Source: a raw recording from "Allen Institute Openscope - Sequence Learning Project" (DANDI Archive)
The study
Head-fixed mice on a running wheel passively watch three 2 s greyscale natural movie clips (A, B, C) while two-photon microscopy images four visual cortical areas at two depths each. Random-order sessions come before and after training in the fixed order A-B-C. The study asks whether cortical neurons come to predict a learned sequence, and whether this is common to several areas.

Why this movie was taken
It is one excerpt of many, not chosen for its content, from a training session (repeats 213-223 of 500; two earlier training sessions on record), 21 min in. Awake female mouse 677038, 113 days old, Cux2-CreERT2;Camk2a-tTA;Ai93; anteromedial visual cortex (AM), 181 µm deep. GCaMP6f in upper-layer excitatory neurons brightens when a cell fires. Left: fluorescence. Right: dF/F against each pixel's median in this clip, 0% black to +33% white, with more smoothing; flickering speckle is noise. Pixels 1.15 µm; 142 frames over 59.26 s, about 0.42 s apart, each averaging four raw frames, which blurs fast events. Motion-corrected by the authors. Clips run back to back, e.g. C 0.8, A 2.8, B 4.8 s, then every 2 s in order. Running is near zero, with small values around 21-33 s and 45-57 s (3 s mean at most 8 cm/s).

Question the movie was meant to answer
Does fluorescence in AM change during the repeated sequence, where, and is any change related to particular clips or to running?

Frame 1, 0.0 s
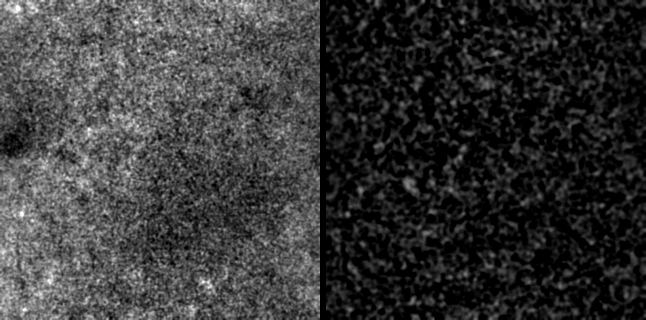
Layer 2/3 pyramidal neurons of AM, a higher visual area, are being read out through GCaMP6f while the mouse watches a familiar A-B-C sequence. When a cell fires, calcium enters through voltage-gated channels and binds the indicator, which brightens quickly and fades over several hundred milliseconds, so each averaged frame reports recent spiking rather than single spikes. These neurons receive visual input from V1 and thalamus, feedback from other cortical areas and local inhibition, and in mouse visual cortex generally their gain also shifts with arousal and running. The experiment asks whether a learned order comes to shape this firing, for example through activity that anticipates the next clip.

At this moment clip B is ending, C is due at 0.8 s, and the mouse is nearly still. The population looks quiet: the dF/F map is mostly fine speckle, with one faint, perhaps soma-sized patch that could be weak activity or noise. Resting fluorescence is dim and diffuse, probably from out-of-focus dendrites and axons with few resolved cell bodies; scattered bright spots may be somata or processes with higher baseline signal. The dark area at one edge is probably a blood vessel or its shadow. Sparse firing is typical of this layer, but one frame cannot show clip selectivity.

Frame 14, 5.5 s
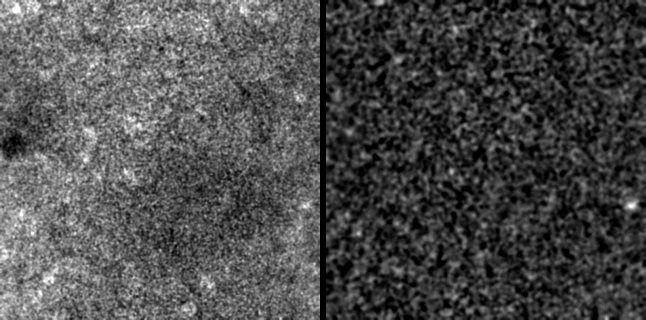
Single AM neurons fire sparsely and one at a time through the first C and A. A soma in one corner brightens during C, to about 15% above baseline at 2.1 s, and largely fades within a second. Another, above the vessel-like shadow, rises 12% at 0.6 s into A (3.4 s) and decays over the next second, which fits a short burst of spikes followed by calcium clearance. A third, at the opposite edge of the field, is faintly raised during A and reaches 17% just as B begins (5.0-5.5 s). Its rise across that change could be a late A response, an early B response, spontaneous firing or anticipation of B, and one pass cannot separate these.

The whole field also brightens early in C (1.3 s), as A starts (2.9 s) and most strongly 0.7 s into B (5.5 s). The B lift adds nearly as much signal over the dimmest tissue as over bright neuropil. GCaMP6f signal in axons and dendrites should scale with the indicator present, so most of this lift is probably screen light reaching the detector, with room for a modest neuropil response. The mouse is nearly still, so running is an unlikely driver.

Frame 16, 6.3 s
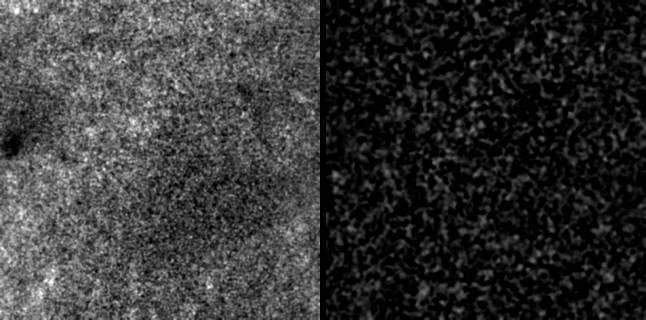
AM's single neurons are quiet again while clip B is still playing. The soma at the field edge drops from about 16% to below 7% within one frame, by 5.9 s, and no other soma stands out from the noise by 6.3 s. GCaMP6f can lose much of its signal in 0.4 s once spiking stops, so this cell probably stopped firing soon after 5.5 s. That places its activity across the A-to-B change and the first part of B only; recurrence at later changes would be the test of a visual response.

The field-wide brightness eases at 5.9 s and drops clearly by 6.3 s, again almost evenly across dim and bright tissue. It therefore probably follows the clip's own luminance more than a wave of synaptic input switching off, although a small neuropil component could be hidden in it. The mouse stays nearly still, so stopping running is an unlikely cause.

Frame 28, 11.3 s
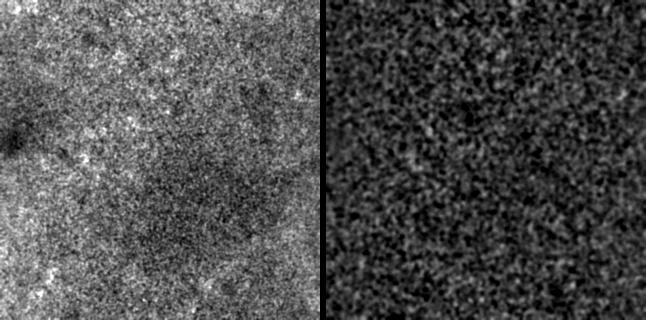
Two AM neurons, probably pyramidal, fire during this second A, and both were active in the first A. The one above the vessel-like shadow reaches 18% at 9.7 s, 0.9 s into the clip, and is absent at 9.2 and 10.1 s. It signalled at a similar moment in the previous A, so an A response is a fair guess after two passes. The soma at the field edge rises 15% at 9.2 s, 0.4 s into A, but does not return as B starts, which makes an A-related response likelier than anticipation of B. A small spot early in C (7.1 s) is gone by 8.0 s and could be a soma or a process.

The field-wide brightness repeats its pattern: up early in C (7.6 s) and as A begins (8.8 s), dimmest late in A (10.5 s), then highest 0.5 s into B (11.3 s). The B lift is about as large over the dimmest tissue as over bright neuropil, so screen light remains the likelier main source. The mouse is nearly still, making running an unlikely cause.

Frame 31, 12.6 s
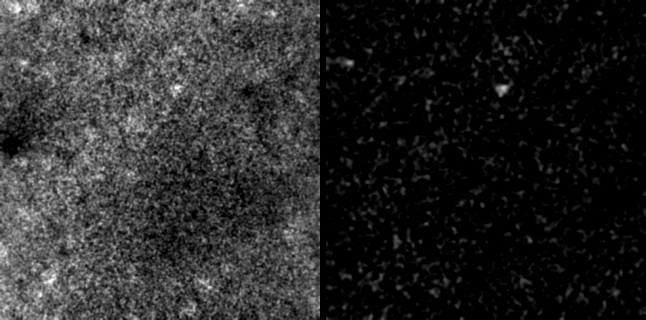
Two AM neurons probably fire one after the other from the middle of clip B. The first, close to the vessel-like shadow, stands out poorly at 11.3 s, then exceeds the 33% ceiling at 11.8 s, leaves a small remnant at 12.2 s and is gone by 12.6 s. That fits a short burst of spikes followed by GCaMP6f decay as calcium is cleared. A second, probable soma about 130 µm away appears at 12.2 s and stays raised at 12.6 s. Neither signalled in the previous B pass, so input from different parts of the clip and spontaneous firing both remain possible. At 12.6 s the neuron above the shadow that fired in both A clips is also weakly raised, so it is not strictly silent in B.

The field-wide brightness eases, then falls sharply by 12.6 s, 1.8 s into B. The single-cell signals persist through that fall, as expected if they arise from local spiking and the field from another source, probably mostly the screen. The mouse remains nearly still.

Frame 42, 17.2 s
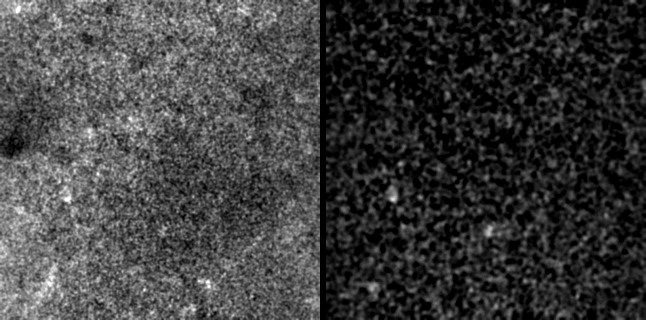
The AM neuron above the vessel-like shadow fires in a third successive A clip, reaching about 17% at 0.7 s (15.6 s), close to its timing in the first two. Such a repeated, brief response at one moment of the clip is what a cell driven by a particular visual feature would show, although its weak signal late in the last B argues against strict selectivity. The edge soma is raised with it at 15.1-15.6 s, also for the third A in a row. The corner soma of the first C is weakly raised 1.0 s into this C (13.9 s), and two more probable somata brighten at 17.2 s, 0.4 s into B.

The field-wide brightness rises early in C (13.4 s), as A starts (15.1 s) and early in B (17.2 s), after a low late in A (16.4 s). It therefore follows every clip, each with its own time course, which fits both screen luminance and stimulus-driven input. Its evenness over dim and bright tissue favours the screen. Running stays near zero.

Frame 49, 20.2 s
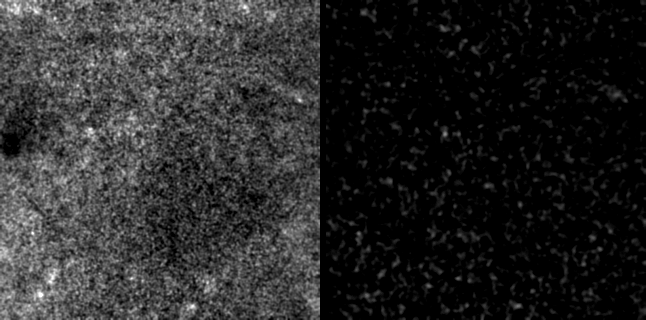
AM's single-cell activity stays brief and scattered as B ends and C begins. The two somata of 17.2 s are indistinct by 17.7 s, consistent with only a few spikes each. Around the B-to-C change a soma in one corner begins to rise at 18.9 s, reaches about 17% at 19.3 s and is nearly gone by 19.8 s, a short burst followed by calcium clearance. This corner is diagonally opposite the one that was active in the first C, so it is a different neuron. A small bright spot near another corner rises with it and fades more slowly; it could be a soma or a process.

The field-wide brightness peaks at 17.7 s, holds at 18.1 s and drops by 18.5 s, 1.7 s into B, then repeats a smaller rise in C (19.3 s) and is low again by 20.2 s. The C rise is no smaller over the dimmest tissue than over bright neuropil, so it probably reports the screen more than synaptic input. Running stays near zero.

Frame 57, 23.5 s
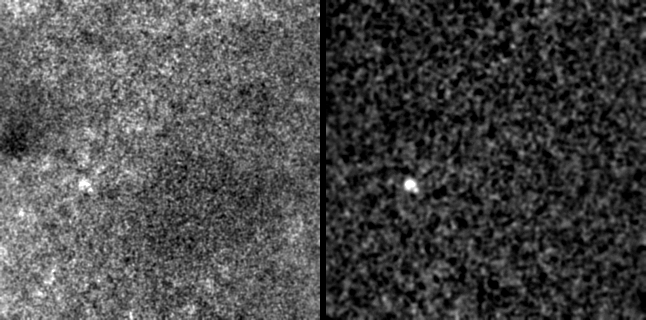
One AM neuron, probably a pyramidal cell near the vessel-like shadow, fires in two separate bouts. It reaches about 23% at 0.6 s into A (21.4 s), decays through 22.7 s as GCaMP6f releases calcium, and is lost by 23.1 s. It then returns above the 33% ceiling 0.7 s into B (23.5 s). Because it was silent at 23.1 s, the second signal is probably new spiking rather than residual calcium. Firing in two different clips argues against strict selectivity. Slow running is recorded from about 21 s, just as this cell becomes active, so movement or arousal is a possible influence.

The neuron above the shadow that fired in the first three A clips stays silent through this one. Its response is therefore not obligatory, as is common for single cells in this layer.

The field-wide brightness is up as A starts (21.0 s), lowest late in A (22.3 s) and high again by 23.5 s, the same clip-locked course as when the mouse was still. Slow running thus does not visibly reshape it.

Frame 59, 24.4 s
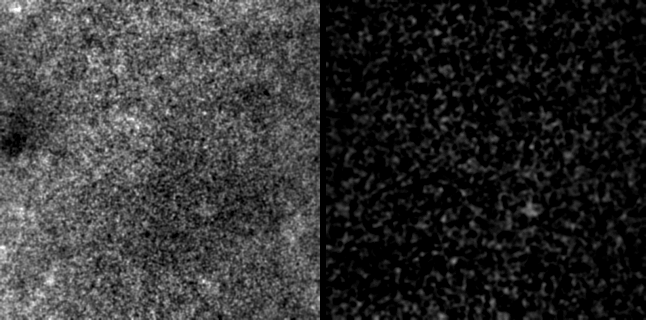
The active AM neuron near the vessel-like shadow probably stops firing soon after 23.5 s. Its signal falls to about half by 24.0 s and is lost by 24.4 s, a decay that GCaMP6f would give as calcium is cleared. The time course resembles the burst near the shadow in an earlier B (11.8 s), but that signal lay about 30 µm away, so it came from another neuron. A second, weak and probable soma is visible at 24.4 s. It is not the cell that came second in that earlier B, so no fixed two-cell order is repeating here.

The field-wide brightness eases, then drops 1.5 s into B, within the range of the earlier passes. Soma outlines stay the same as it falls, so the imaged plane is not visibly moving. The drop occurs during slow running just as it did at rest, which fits a source set by the clip.

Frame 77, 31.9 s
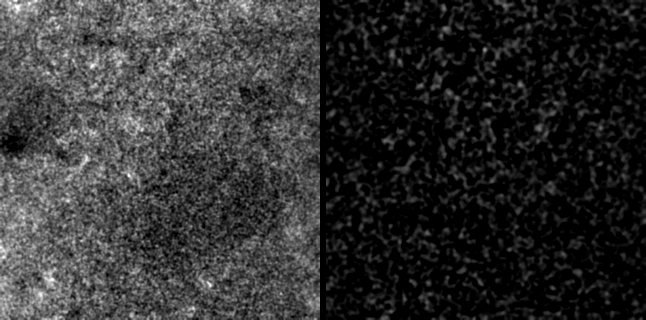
The AM neuron near the vessel-like shadow, probably pyramidal, goes on firing through several clips. It is faintly raised 0.8 s into C (25.6 s), above the 33% ceiling late in A (28.2-28.6 s), and still decaying at 29.4 s, with a weak return late in B (30.7 s). The position matches the bouts at 21.4 and 23.5 s, so one cell has now been active in A, B and C. That argues against a response to one clip and weakens anticipation of B as the reason for its late-A burst. All these bouts fall within the slow-running period, so a link to movement or arousal is a fair guess.

The neuron above the shadow is weakly raised 0.9 s into A (27.7 s), its fourth A response in five clips. A compact spot in C (25.6-26.1 s), gone by 26.9 s, may be a process. A soma near the field edge, about 30 µm from the earlier edge cell, is modestly raised from 25.2 to 28.6 s.

The field brightens early in B for a fifth time and is low by 1.8 s, as it was at rest.

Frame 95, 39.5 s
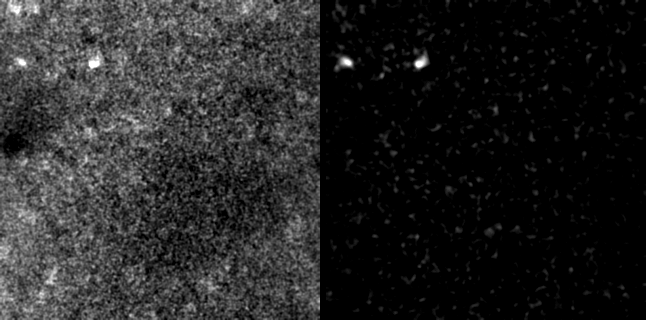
Several AM neurons, probably pyramidal, fire in sequence from the middle of C into A. The corner soma that was active in two earlier C clips exceeds the 33% ceiling by 1.0 s into C (37.8 s) and stays high to 38.7 s, fading by 39.5 s. Because it is the same cell, responding in three C clips, a C preference is possible, though most C clips leave it silent. Two near neighbours brighten briefly at 38.2 and 38.7 s.

A soma above the vessel-like shadow then fires as A starts (39.1 s). One frame later, at 0.6 s into A (39.5 s), the neuron that has repeatedly fired in A joins it, about 85 µm away. They overlap but do not start together. The A neuron has now fired in five of seven A clips, always at 0.6-0.9 s; the previous A (33.2-34.5 s) was one of its misses. This makes an A response likely.

The field is low late in A (34.5 s) and high early in B (35.7 s), with the mouse nearly still again, so neither that pattern nor these bursts requires running.

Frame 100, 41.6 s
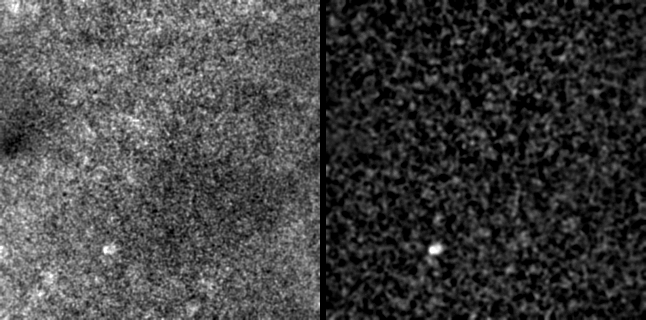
Single AM neurons fire in turn from A into B. Of the two cells above the vessel-like shadow, the one that started first loses its dF/F signal by 39.9 s, while the repeated A responder, which started a frame later, fades through 39.9 s and is nearly gone by 40.3 s. Their staggered ends thus follow from staggered starts and need no difference in calcium clearance. A soma at another edge of the field brightens at 40.8 s and is mostly faded by 41.2 s. Firing this close to the clip change could be a late-A response, anticipation of B or spontaneous. A further soma emerges faintly at 41.2 s and is strong at 41.6 s, well above its surroundings, so local spiking is likely.

The field-wide brightness is low late in A (40.3 s) and at the change (40.8 s), then lifts through 41.6 s for the seventh B in a row. The lift is no smaller over the dimmest tissue, so it probably reports the screen, and it says little about whether AM's inputs anticipate B. The mouse is nearly still, so running is not needed.

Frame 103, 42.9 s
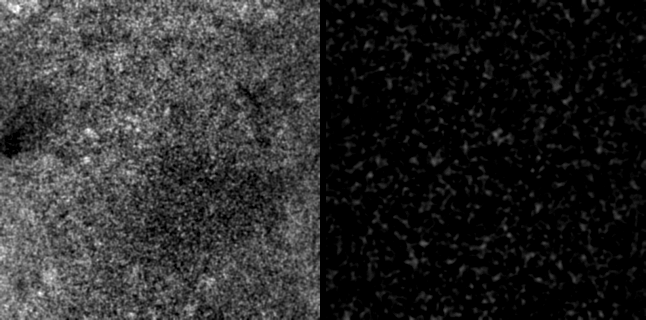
AM's single neurons fall quiet through the second half of B. The soma that was strong at 41.6 s loses its signal within one frame, which a brief burst ending just after 41.6 s could explain, since GCaMP6f can lose most of a small transient in 0.4 s. Other somata keep their outlines, so there is no sign that the cell left the imaged plane. No second soma follows, and most neurons active in earlier B clips are silent here, so firing in B is unreliable from pass to pass. Isolated single spikes would mostly be missed, because in this kind of mouse GCaMP6f detects few of them (PMC8060029).

The field-wide brightness eases by 42.0 s, falls clearly by 42.5 s and is lowest at 42.9 s, as C begins. This repeats the earlier declines and is probably set mostly by the clip's luminance. The mouse stays nearly still, so a change in running is an unlikely cause.

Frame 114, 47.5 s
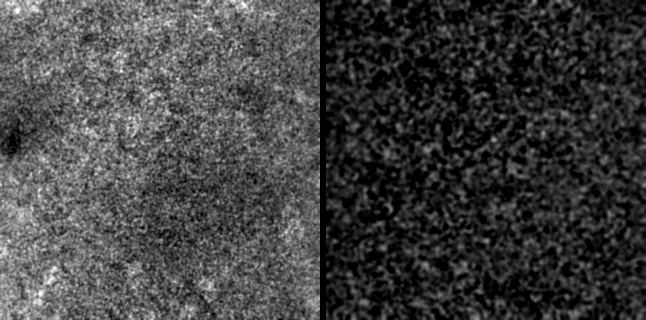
The AM neuron above the vessel-like shadow, probably pyramidal, fires in clip A again. Its signal is faint 0.5 s into A (45.4 s), reaches 19% by 0.9 s (45.8 s) and is gone by 46.2 s, a short burst followed by GCaMP6f decay. It is the same cell by position that fired in five earlier A clips, so it has now responded in six of eight, always 0.6-0.9 s after A starts, with only one weak signal elsewhere, late in a B. That is good evidence for a visual response to a particular part of A. It has responded both at rest and around slow running, which resumes from about 45 s, so running does not explain it.

The field-wide brightness is moderately raised in C (43.7 s), low by 44.1 s, briefly up as A starts (45.0 s), low late in A (46.7 s) and high again 0.6 s into B (47.5 s). The B lift is, if anything, slightly larger over the dimmest tissue than over bright neuropil, so it is probably mostly screen light.

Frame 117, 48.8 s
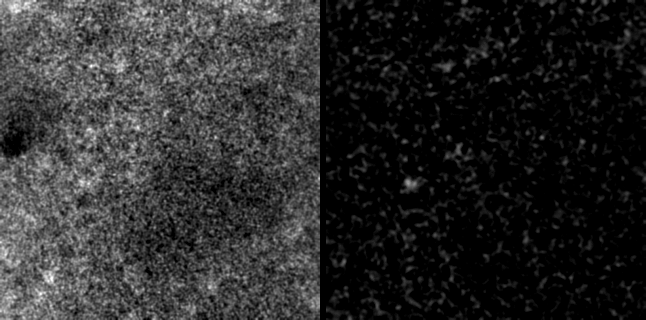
The AM neuron beside the vessel-like shadow that fired repeatedly between 21 and 31 s fires again, in the second half of clip B. It is silent 0.6 s into B, raised 16% by 47.9 s, strongest at 48.3 s (26%) and a remnant by 48.8 s, which fits spiking over several hundred milliseconds followed by GCaMP6f decay. It was silent from 31 to 47 s, while the mouse was nearly still, and returns as slow running is recorded again. With bursts in A, B and C behind it, movement or arousal now explains this cell better than any one clip, though two running periods are few. In AM, running lowers activity in more neurons than it raises (PMC8967903), so such a cell would belong to a minority. The nearby burst at 11.8 s came from a different cell about 30 µm away.

The field-wide brightness eases as this cell brightens, then falls by 48.8 s, 1.8 s into B. The two signals therefore have different sources: local spiking in the cell, and probably mostly screen light across the field.

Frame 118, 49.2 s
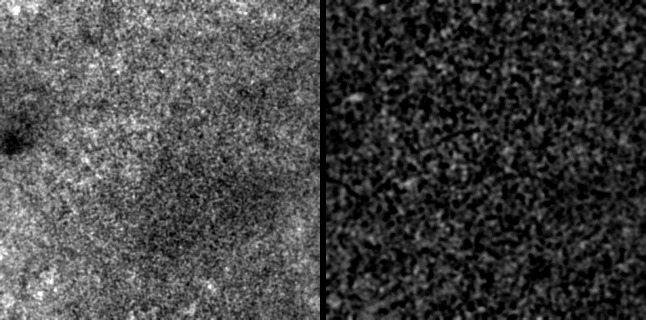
Two AM neurons carry the local activity as clip C starts. The neuron beside the vessel-like shadow that fired late in B is down to about 9%, consistent with continuing GCaMP6f decay rather than new spiking. Above the shadow a small spot appears that was not evident at 48.8 s; it could be a soma starting to fire or a process. It lies about 40 µm from the neuron that repeatedly fires in A, so it is a different cell and does not weaken that neuron's A preference.

The field-wide brightness lifts strongly 0.3 s into C, above the level reached so soon in earlier C clips. Similar early-C rises have followed every B-to-C change, so the clip sets their timing. The size of this one is less typical and could include some neuropil response or an effect of slow running. One pass cannot tell.

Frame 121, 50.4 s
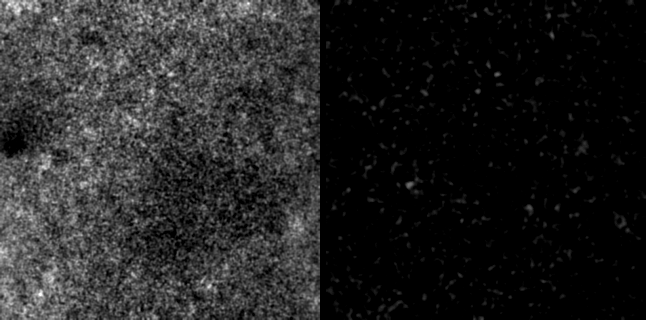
Several AM neurons, probably pyramidal, fire close together from the middle of clip C. The spot above the vessel-like shadow grows into a round, soma-sized signal, strongest 1.1 s into C (50.0 s, 21%) and gone by 50.4 s, so a spiking soma is now likelier than a process. It is not the neuron that fires in A, which stays silent throughout.

Beside the shadow, a cell exceeds the 33% ceiling at 49.6 s and fades by 50.0 s. Its neighbour, about 20 µm away, rises again to 14% at 50.0 s and leaves a remnant at 50.4 s. This neighbour is the neuron that fired late in B, so the renewed rise suggests fresh spiking. Its activity across clips during slow running fits movement or arousal better than a single clip. A fourth small signal, elsewhere in the field, is seen only at 49.6 s.

The field-wide brightness peaks at 49.6 s and collapses by 50.4 s, 1.5 s into C. The changes are somewhat larger over bright tissue than dim tissue here, so neuropil may contribute to this pass, on top of light from the screen.

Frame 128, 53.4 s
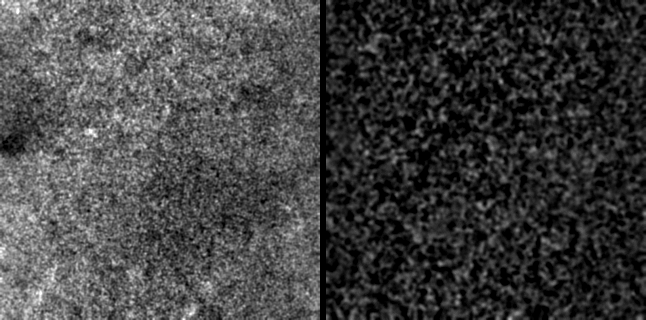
The AM neuron above the vessel-like shadow gives its strongest response yet to clip A, 29% at 0.8 s (51.7 s), falling to 6% by 52.1 s as calcium is cleared. It is silent 0.4 s into A, so the onset again falls within the same narrow part of the clip. It has now fired in seven of nine A clips, which makes a stimulus-driven response much likelier than chance.

Other neurons probably fire in turn. The cell beside the shadow regrows from a remnant to about 11% around the C-to-A change (50.9 s), suggesting fresh spikes, and is gone by 51.3 s. It then stays silent through the fastest running recorded (8 cm/s, 51-54 s), so running speed alone does not drive it. A compact spot nearby, soma or process, appears only at 52.1 s. A distant, probable soma stands out at 53.0 s, at the A-to-B change, and is indistinct by 53.4 s; this could be a B-onset response, anticipatory or spontaneous.

The field is dim late in A (52.5 s) and at the change (53.0 s), then brightens by 53.4 s for the ninth B, about equally over dim and bright tissue, as expected for mainly screen light.

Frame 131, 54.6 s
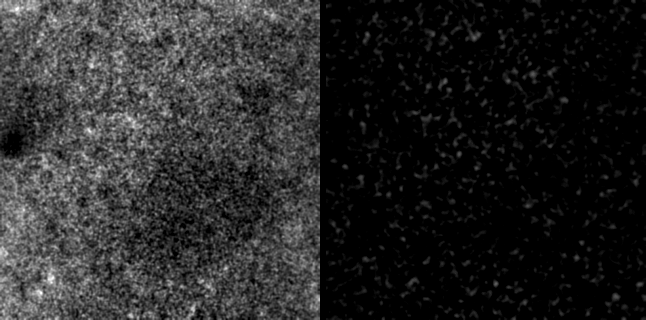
AM's single neurons stay quiet through the middle and end of clip B. No soma clearly rises above the background or noise, and none is left glowing as the field dims. The neuron beside the vessel-like shadow, active late in the previous B, does not fire here although slow running is still recorded, so neither B nor slow running is enough to drive it. Unreliable firing of this kind is common in this layer, and isolated spikes may also go undetected.

The field-wide brightness stays raised at 53.8 s, eases only slightly by 54.2 s (1.3 s into the clip) and falls across the whole field by 54.6 s, completing the ninth rise and fall in B. The fall is close in size over dim and bright tissue, so it probably follows the end of a bright part of the clip on the screen. Waning drive or inhibition of axons and dendrites could add only a modest part. Similar falls occurred without running.

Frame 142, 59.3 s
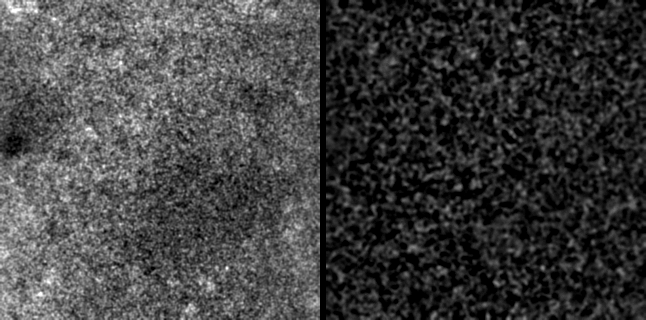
Three AM neurons with distinct timing fire as the sequence repeats. A soma above the vessel-like shadow is strong as C starts (55.1 s, 22%) and decays by 56.3 s. A corner neuron then exceeds the 33% ceiling 1.4 s into C (56.3 s), stays there until 0.3 s into A and is lost by 57.6 s. It was also briefly active in one earlier C, and its neighbour, 28 µm away, fired in three, so a C preference in this corner is possible but unproven. The repeated A neuron follows at 0.7 s into A (57.6 s, 14%). It has responded in eight of ten A clips at 0.6-0.9 s, at rest and around slow running, and is the clearest clip-locked cell of the recording. A visual response explains this without learning, which cannot be judged without random-order sessions.

The field-wide brightness follows all three clips, up early in C (55.5 s) and as A starts (57.2 s), lowest late in A (58.4 s) and up early in B for the tenth time (59.3 s). The B rise is equal over dim and bright tissue, so it is probably mostly screen light and is weak evidence about population activity. Running is near zero by then.

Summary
Layer 2/3 excitatory neurons in AM combine visual and feedback input, and local inhibition keeps their firing sparse. GCaMP6f reports their bursts as brief calcium rises and misses most isolated spikes (PMC8060029). The clearest response came from one neuron above the vessel-like shadow. It fired 0.6-0.9 s into eight of ten A clips (3.4, 9.7, 15.6, 27.7, 39.5, 45.8, 51.7, 57.6 s), missed two, and was otherwise raised only once, weakly, in B (12.6 s). A corner cell fired in three C clips (2.1, 13.9, 38.2 s). Another cell, beside the shadow, burst in A, B and C, almost only between 21-31 s and 48-51 s. Most signals faded within about a second, as expected when calcium is cleared.

The whole field also rose and fell with every clip: briefly as A began, broadly in B and through the first second of C. These changes were nearly equal over dim and bright tissue, so they are probably mostly screen light reaching the detector, with at most a modest neuropil part. Soma outlines stayed stable, with no sign of the imaged plane moving.

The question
Partly answered. Fluorescence changes across the field and in separate somata. The field-wide change is tightly tied to the clips, but it is poor evidence of neural activity. A nearly identical time course appears in AM of this mouse in an earlier session and of another mouse, and in a random-order session it still follows clip identity, so it does not need the learned order. Single cells are better evidence: one is reliably related to A, and a C preference is a hint. Running is not required for either. One cell's bouts began during the slow-running periods, but it was silent during the fastest running, so a link to movement or arousal is only suggestive. Firing around clip changes (5.0, 40.8, 53.0 s) did not recur reliably, so anticipation is not shown. Learning cannot be judged from this excerpt.

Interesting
1. One neuron marks nearly the same moment of A on most repeats (51.7 s is its strongest response). It may detect a feature in that part of the clip. I am confident of the timing, less so of the cause. Presenting A in random order, and cut into pieces, would separate a feature response from a place in the sequence.

2. One cell fires in all three clips, but in two bouts near slow running (21-31, 48-51 s). Arousal or movement could drive it, although in AM running lowers activity in more neurons than it raises (PMC8967903). With only two periods, chance remains possible. Pupil and running records across all 500 repeats would test this.

3. The field-wide signal looks like a population response but adds about as much signal to dim tissue as to bright. I am fairly sure that most of it does not scale with GCaMP6f. Recording with the laser off while the clips play would measure the screen light directly, and what remains after subtraction would show the true neuropil response.

